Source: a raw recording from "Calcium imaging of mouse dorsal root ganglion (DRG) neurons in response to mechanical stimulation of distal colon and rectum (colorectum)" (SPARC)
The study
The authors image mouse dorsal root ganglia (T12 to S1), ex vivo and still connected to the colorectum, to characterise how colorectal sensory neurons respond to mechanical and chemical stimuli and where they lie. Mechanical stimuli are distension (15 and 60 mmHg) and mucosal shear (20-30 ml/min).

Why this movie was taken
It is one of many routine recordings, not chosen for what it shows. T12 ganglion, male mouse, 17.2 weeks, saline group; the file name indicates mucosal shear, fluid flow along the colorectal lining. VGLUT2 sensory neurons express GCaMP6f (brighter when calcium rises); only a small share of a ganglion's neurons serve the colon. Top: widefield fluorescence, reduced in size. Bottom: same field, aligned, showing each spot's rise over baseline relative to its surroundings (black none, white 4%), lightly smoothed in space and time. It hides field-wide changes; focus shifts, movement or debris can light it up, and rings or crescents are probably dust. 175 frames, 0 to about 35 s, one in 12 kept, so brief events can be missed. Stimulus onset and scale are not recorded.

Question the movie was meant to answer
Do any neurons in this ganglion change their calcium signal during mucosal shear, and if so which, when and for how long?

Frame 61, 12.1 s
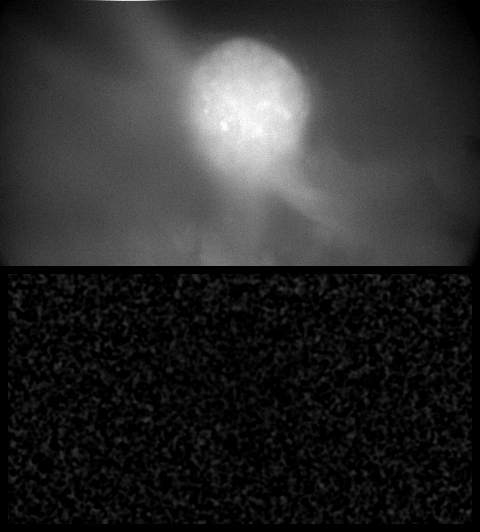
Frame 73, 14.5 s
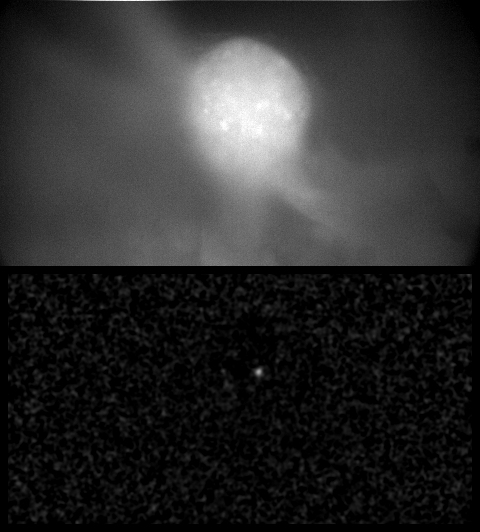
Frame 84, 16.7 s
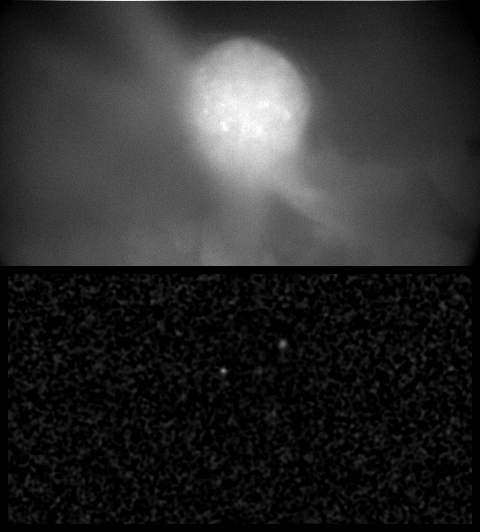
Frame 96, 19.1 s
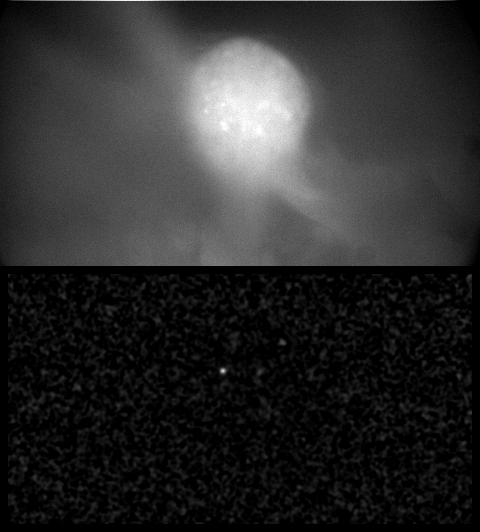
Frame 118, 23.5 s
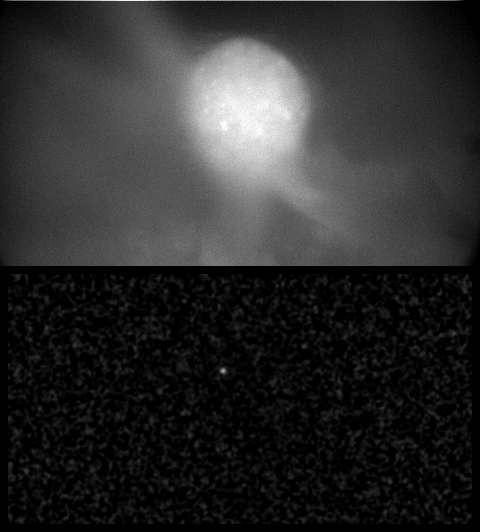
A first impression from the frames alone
Three separated neurons step up within about half a second near 16.5 s, then follow different time courses. The edge cell rises from nothing, the persistent cell jumps from about 2% to 3.6% and the central cell revives, all at nearly the same time. They then diverge: one holds a plateau, one fires two short bursts and one stays low. With most of the ganglion silent, this near-synchrony is the best sign of a shared peripheral event, such as a flow change or a colonic contraction, read out by endings with different adaptation. Smoothing in time and the sparse frames may make the onsets look closer than they are, and chance remains possible.

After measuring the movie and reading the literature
Two gut-sensing neurons brighten together during flow
During fluid flow over the colon lining, two well-separated sensory neurons brightened together at about 16.6 seconds, and nearly did so again when the same colon was distended, but chance is not ruled out and the supposed third partner is only weakly supported.

The movie asks which T12 neurons respond when fluid shears the colorectal lining. The first reader proposed that three separated neurons stepped up together near 16.5 s, a sign of a shared event in the gut wall. The tests that would settle the cause, namely a flow log, colon video, blank runs and full-rate traces, cannot be run on these data.

Two of the three cells hold. The persistent cell takes its second step and the edge cell starts its first transient at frame 84 (interval 83-84 for each), about 16.6 s. Both stand clear of background (z 6.0 and 7.8) and appear in raw fluorescence, so smoothing did not make them. No tissue shift or ganglion-wide change accompanies them. They then diverge: one stays high, the other flashes twice.

The central cell is doubtful. It responded at frame 70, with the persistent cell's first small step, and was decaying. Its "revival" exceeds background in the processed panel (+0.43%, background maximum 0.35) but not in the fluorescence panel (z=0.4). Three-way coincidence: p=0.30.

In distension of the same ganglion at the same focus, all three cells respond again. The edge and persistent cells restart at frames 103 and 106, with similar response forms; the central cell waits until frame 141. So both edge episodes (2 of 2) come with a persistent-cell step within three frames, but only 2 of 4 persistent-cell steps come with an edge episode.

Statistics are mixed. For this pair alone, circular shifts give p=0.012 and 0.024. Corrected for all pairs of active cells, p is 0.19-0.67 and 0.25-0.45, and an onset-only test in distension gives 0.12-0.21. Other movies could not test the pair.

I still favour a common mechanical event at the colon read by two afferents with different time courses (50%, inference), because the match recurs in a second recording. Chance among stimulus-driven cells is close behind (37%). Coupling in the ganglion is less likely: the cells are ~66 pixels apart, and the persistent cell ignored the edge cell's second burst. A contraction cannot be told from a flow change.

The nearest paper opened, PMC7991386, establishes that colorectal neurons can respond to shear, distension or both, with single-spike transients of about 1.3 s; the edge cell's flashes may be one or a few spikes. I found no onset comparison between neurons there; figures were unavailable. Synchrony within single afferent axons of stretched colon is a different matter.

Verdict: a real pairwise co-onset in one ganglion, loosely repeated once, ordinary in kind and not statistically secure.

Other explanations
1. Chance overlap of independently firing, stimulus-driven afferents: ~37%. For: none of the all-pairs-corrected tests is significant; the onset test fails in distension; the pair was chosen after inspection; other onsets are scattered (f70, f161, f168). Against: the pair recurs in a second recording with the same response forms.
2. Coupling within the ganglion (glia, gap junction) or a shared parent axon: ~8%. For: pair recurs. Against: ~66 px apart; P stepped at f70 without E; P did not change at E's second burst in the flow movie. Not directly testable here.
3. Motion, focus or processing artefact for P and E: ~5%. For: sub-pixel shifts elsewhere (f37-40, f145), and in distension the ganglion also jumps by up to ~0.7 px between frames around f92-113, so artefact is less firmly excluded there. Against: no shift at f78-90, flat whole-ganglion signal, raw intensities rise. For C's small revival, noise or processing is a live option.
4. A valve step at ~16.6 s, a form of the best explanation, cannot be excluded. The visible tissue shifts do not coincide with it, but they are not a stimulus log.

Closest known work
Nearest: PMC7991386 (opened; not read to the end): same lab, preparation and stimuli, multi-neuron responses and the class responding to both stimuli. What is left as new: only the onset match of one pair in one ganglion, which is not statistically secure.
PMC6513768 (opened in part): L5-S1 version, 791 afferents; Fig. 3 caption shows responses to distension and to shear; transients return in 1-2 s, so E's flashes are compatible with one or a few spikes. No coincidence analysis in the passages read.
PMC3791392 (opened in part): synchronous stretch-evoked calcium transients in varicosities of single rectal afferent axons, with nifedipine present. Differs: within one axon, not between somata.
Kim et al. 2016, PMC5017920 (could not be opened): title on coupled activation of primary sensory neurons seen in a reference list; that it concerns neighbouring neurons after injury is recollection, a lead only.
PMC6288476 (not opened; abstract opening only): review of colorectal spinal afferents.

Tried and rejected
Three-cell synchrony: not supported (triple shuffle p=0.30 in flow, 0.19 in distension; C z=0.4 in the upper panel, though +0.43% in the lower).
Pair synchrony as a statistically secure finding: not supported after correction over all pairs (p 0.19-0.67 in flow, 0.25-0.45 in distension).
Motion as cause in the flow movie: no shift at f78-90. Whole-ganglion change: flat. Contamination of C: its later centroid drifts up to ~1 px, too small to decide.
Lyr1 and Lyr2 as simultaneous planes: high-pass intensity correlations -0.10 to 0.10, motion steps differ, so treated as separate recordings. P and E in Lyr1 movies: no clear response, but different focus. T13 movie: only one cell passed the step threshold, no pair to test. E-E cross-correlation between movies peaks at 0.49, lag 18 frames, next values 0.37: weak support, n=1.

